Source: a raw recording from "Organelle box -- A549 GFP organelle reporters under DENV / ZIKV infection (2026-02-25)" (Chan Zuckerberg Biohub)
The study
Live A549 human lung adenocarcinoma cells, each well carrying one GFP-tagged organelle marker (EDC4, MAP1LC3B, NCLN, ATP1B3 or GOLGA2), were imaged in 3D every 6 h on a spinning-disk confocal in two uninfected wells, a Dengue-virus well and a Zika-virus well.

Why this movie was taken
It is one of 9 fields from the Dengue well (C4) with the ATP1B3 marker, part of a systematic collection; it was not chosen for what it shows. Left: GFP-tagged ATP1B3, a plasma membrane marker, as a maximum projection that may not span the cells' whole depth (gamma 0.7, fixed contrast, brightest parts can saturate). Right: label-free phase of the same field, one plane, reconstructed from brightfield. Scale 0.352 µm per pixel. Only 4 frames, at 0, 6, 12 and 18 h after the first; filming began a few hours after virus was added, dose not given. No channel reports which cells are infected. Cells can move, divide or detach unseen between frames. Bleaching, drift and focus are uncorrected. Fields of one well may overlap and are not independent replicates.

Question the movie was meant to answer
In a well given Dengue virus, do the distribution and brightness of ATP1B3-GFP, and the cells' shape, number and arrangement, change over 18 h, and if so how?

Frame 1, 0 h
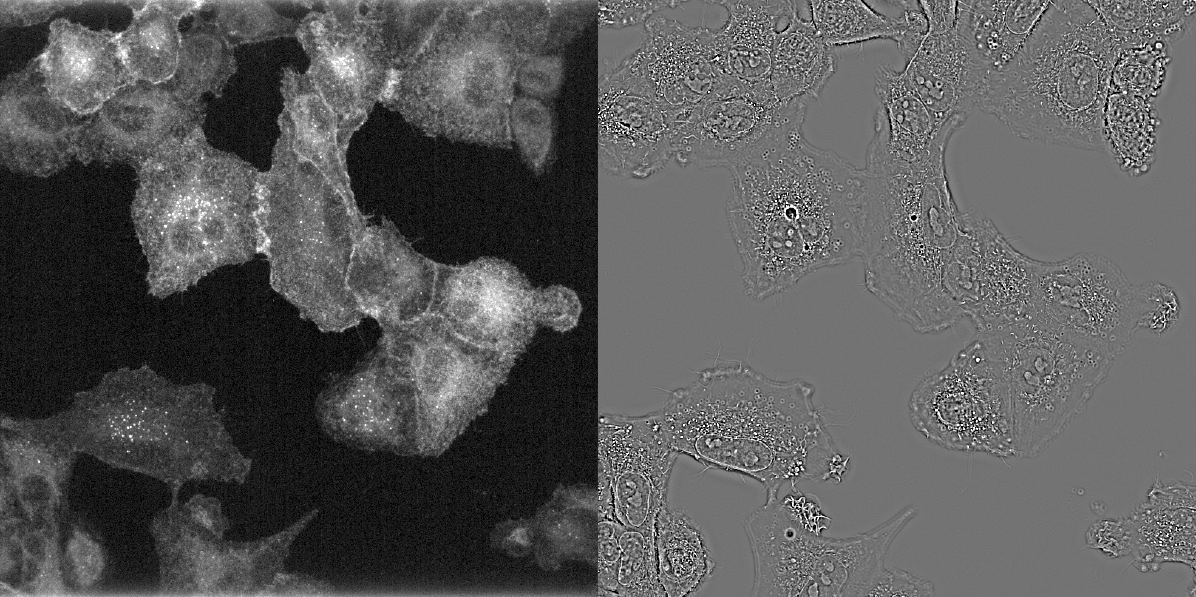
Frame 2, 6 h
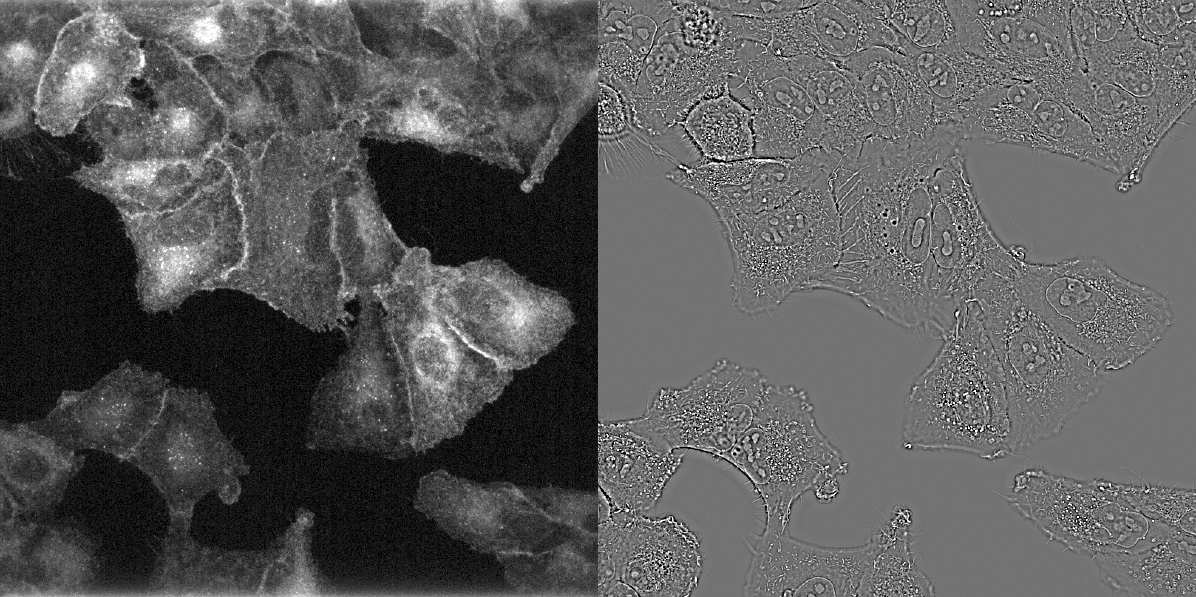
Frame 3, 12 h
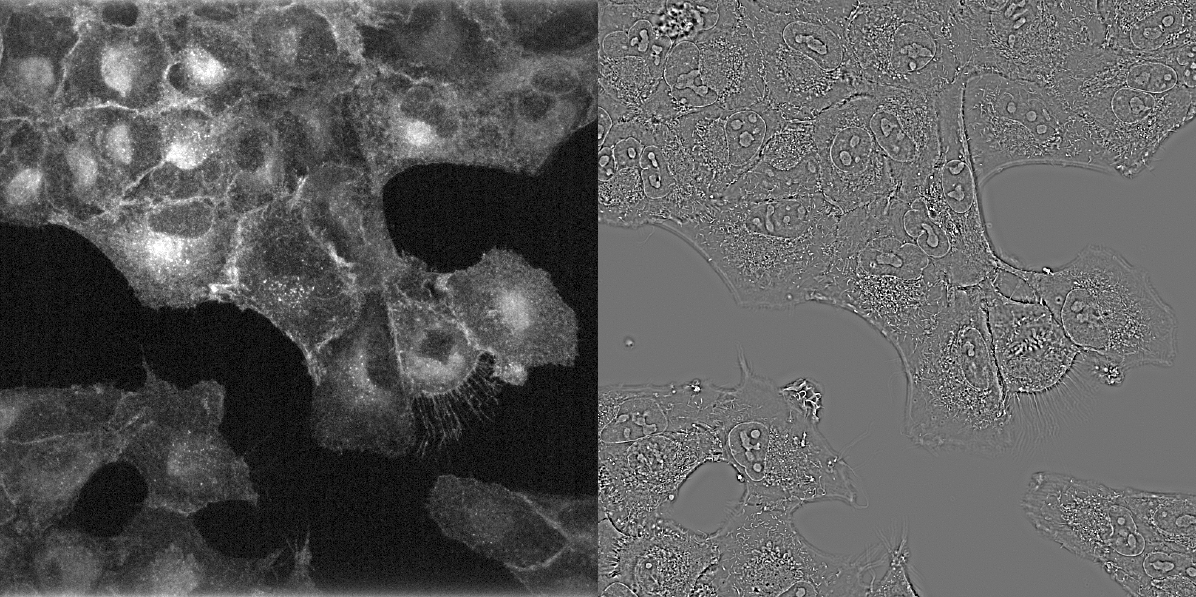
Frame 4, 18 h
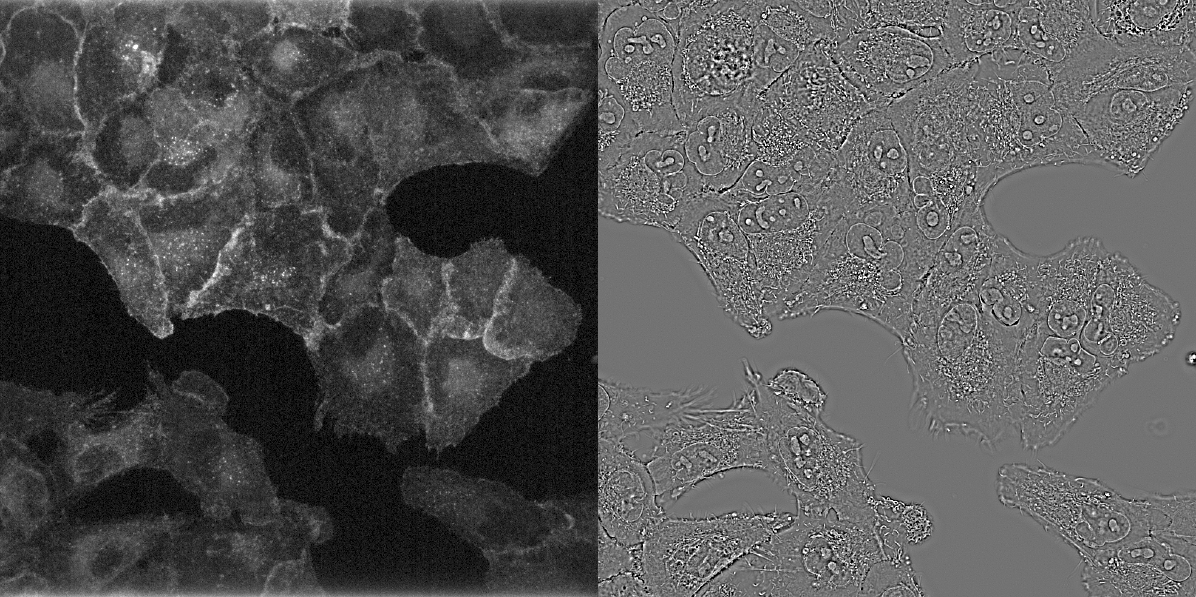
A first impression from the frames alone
ATP1B3 dims across the whole population between 12 and 18 h while the cells stay spread and joined. Seen: almost every cell is dimmer at 18 h, yet borders stay drawn and cells remain flat with clear nuclei. According to the notes, two other Dengue fields dimmed more and uninfected fields hardly changed. Known: Dengue represses host translation, and lower ATP1B3 has been reported in a fraction of infected A549 cells. Inference: synthesis of the pump subunit falls or its degradation rises before any visible damage. The drop is nearly uniform, including in the lower island, so infection would have to be near-universal, act through a secreted signal such as interferon, or be mimicked by a well-wide focus or medium effect.

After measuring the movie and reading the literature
Dengue-well cells lose sodium-pump signal while looking intact
In one field of a well given Dengue virus, a typical lung cell's glow from a tagged sodium-pump subunit fell by about a third in six hours (25 of 27 cells ended below the earlier median) while almost all stayed flat and joined; the cause was not tested.

What could not be tested comes first: no channel marks infected cells, the raw stacks are not available, and there is one Dengue and one Zika well. The dimming is therefore measured, while its cause is inferred.

The sodium-potassium pump sits in the plasma membrane, and its beta-3 subunit is followed here as a GFP fusion. Between 12 and 18 h the main field dims. Around nuclei picked in the phase image, median signal fell from 0.159 (26 cells) to 0.107 (27 cells), and 25 of 27 cells at 18 h lay below the 12 h median. The same test gave 15 of 29 and 17 of 23 in two mock fields, with medians at 0.98 and 0.88. Fixed tiles agree: 91% dimmer, median 0.67, against roughly half in earlier steps. The field total fell from 1.14 to 0.79 as covered area grew, so spreading alone is not enough. Most cells remain flat with clear nuclei. The fall is not uniform: 0.64 in the upper island, 0.78 in the lower.

It repeats in both other Dengue fields and, earlier, in the Zika field. The mock fields fell little or not at all over the same step. Against this reading, one mock field lost 21% of mean brightness between 6 and 18 h, one Dengue field began to fall by 12 h, and rims of the main field were declining before 12 h.

Projection may contribute. It may miss the upper parts of cells, the mounds beside nuclei fade most, and thin rims lose less than deep regions. Rims and tracked cells still dim, so I doubt it is the whole answer, but only the stacks can settle it.

Contacts seem to fade less than the cell bodies. Over 18 h this contrast rises in all four virus fields and ends higher than in mock. Bootstrapping weakened it: in the last step the intervals separate in only one of three Dengue fields, and one mock field reached a similar value at 6 h. I keep it as a lead.

The most economical explanation is known biology. Dengue and Zika repress host translation, in A549 too (PMC5225315), and Dengue-infected A549 cells degrade host messenger RNA (PMC8177694). Interferon acting on neighbours and faster removal of the pump are not excluded. I found no report of ATP1B3 falling in Dengue infection and could not verify the first reader's statement that one exists; the record shows no such result. I score this as a modest new instance of a known effect. Stack sums over all fields, and the archive's other markers, would show whether it is specific to this pump.

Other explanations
1. Projection range, focus or cell height (0.2). The projection may not span the cells, so it could produce part of the fall. FOR: mounds beside nuclei fade most; deep regions x0.66 but thin rims x0.76. AGAINST: rims still dim, contacts stay sharp, and the fall recurs in four fields of two wells. The rim is not a clean control: rims fall 27% over 18 h in mock un1_5.
2. Other well effect: medium, inoculum, position (0.12). FOR: one well per virus. AGAINST: two virus wells fall on different schedules, two mock wells hardly fall.
3. Bleaching (0.03 as sole cause): mock fields have the same frame spacing and a smaller or no fall.
4. Crowding (0.05): mock fields reach cover 0.86 and 0.80 without the 12-18 h fall.
5. Spreading, division, migration across the frame (0.05 as sole cause): field total falls 1.14 to 0.79, but cells entering or leaving were not tracked.
6. Signal such as interferon to uninfected neighbours (0.2 as contributor; untested). FOR: single-peak shift (pixel histogram). AGAINST: a high dose gives the same; translation repression also occurs in Huh7, which that paper contrasts with immunocompetent A549.
7. Faster endocytosis or degradation (0.2; untested). FOR: the beta subunit is removed this way in lung cells under high CO2 (abstract); some cells show puncta at 18 h. AGAINST: no general gain of puncta by eye; puncta were not counted.
Rivals overlap and need not sum to one.

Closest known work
Nearest, opened at passages: PMC5225315. Same: Dengue and Zika, A549 among the cells, general loss of host protein synthesis from about 18 h. Differs: polysomes and puromycin; no ATP1B3 in the passages read. Left as new: the live fall of one membrane protein's GFP signal, before most cells look damaged, in one well per virus.
PMC8177694 (opened at passages): Dengue-infected A549 lose GAPDH mRNA via RNase L. Differs: mRNA, 48 h, low dose, patchy.
PMC7363852 (opened, only a reference-list passage returned; abstract): sodium-pump blockers inhibit Zika. Differs: pump as drug target, not its abundance.
PMC9456234 (opened at passages): ATP1B3 nearly absent without EMC10 in mouse sperm. PMC6609633 (opened at passages) and PMC6521869 (abstract only): Dengue and Zika use the EMC. A lead only.
PMC8283768, PMC7073107 (abstracts only): beta subunit degraded or kept in the ER in lung cells under high CO2; no virus.

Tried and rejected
First ridge measure (top-hat pixels): noise-sensitive; replaced by long-ridge detection with a noise-matched dimming control (dimmed DENV_3 frame 1.96-2.00 against 1.95) and a block bootstrap, which weakened the claim: intervals overlap between 12 and 18 h in DENV_8 and DENV_0.
Thin rim as focus control: not clean, since mock rims fall too.
Integrated single-cell signal: abandoned, as outlines are not equivalent between frames; summed ratios 0.48-0.86.
DENV_0 isolated cell group: summed signal 4498, 5256, 4601, 3056; supports a fall, but the group also expands and one object is not a test.
Two peaks (infected versus not): not seen in main-field pixels, but some cells in DENV_8 and DENV_0 stay bright, so a mixed population there is not excluded.
Saturation and background drift: rejected.

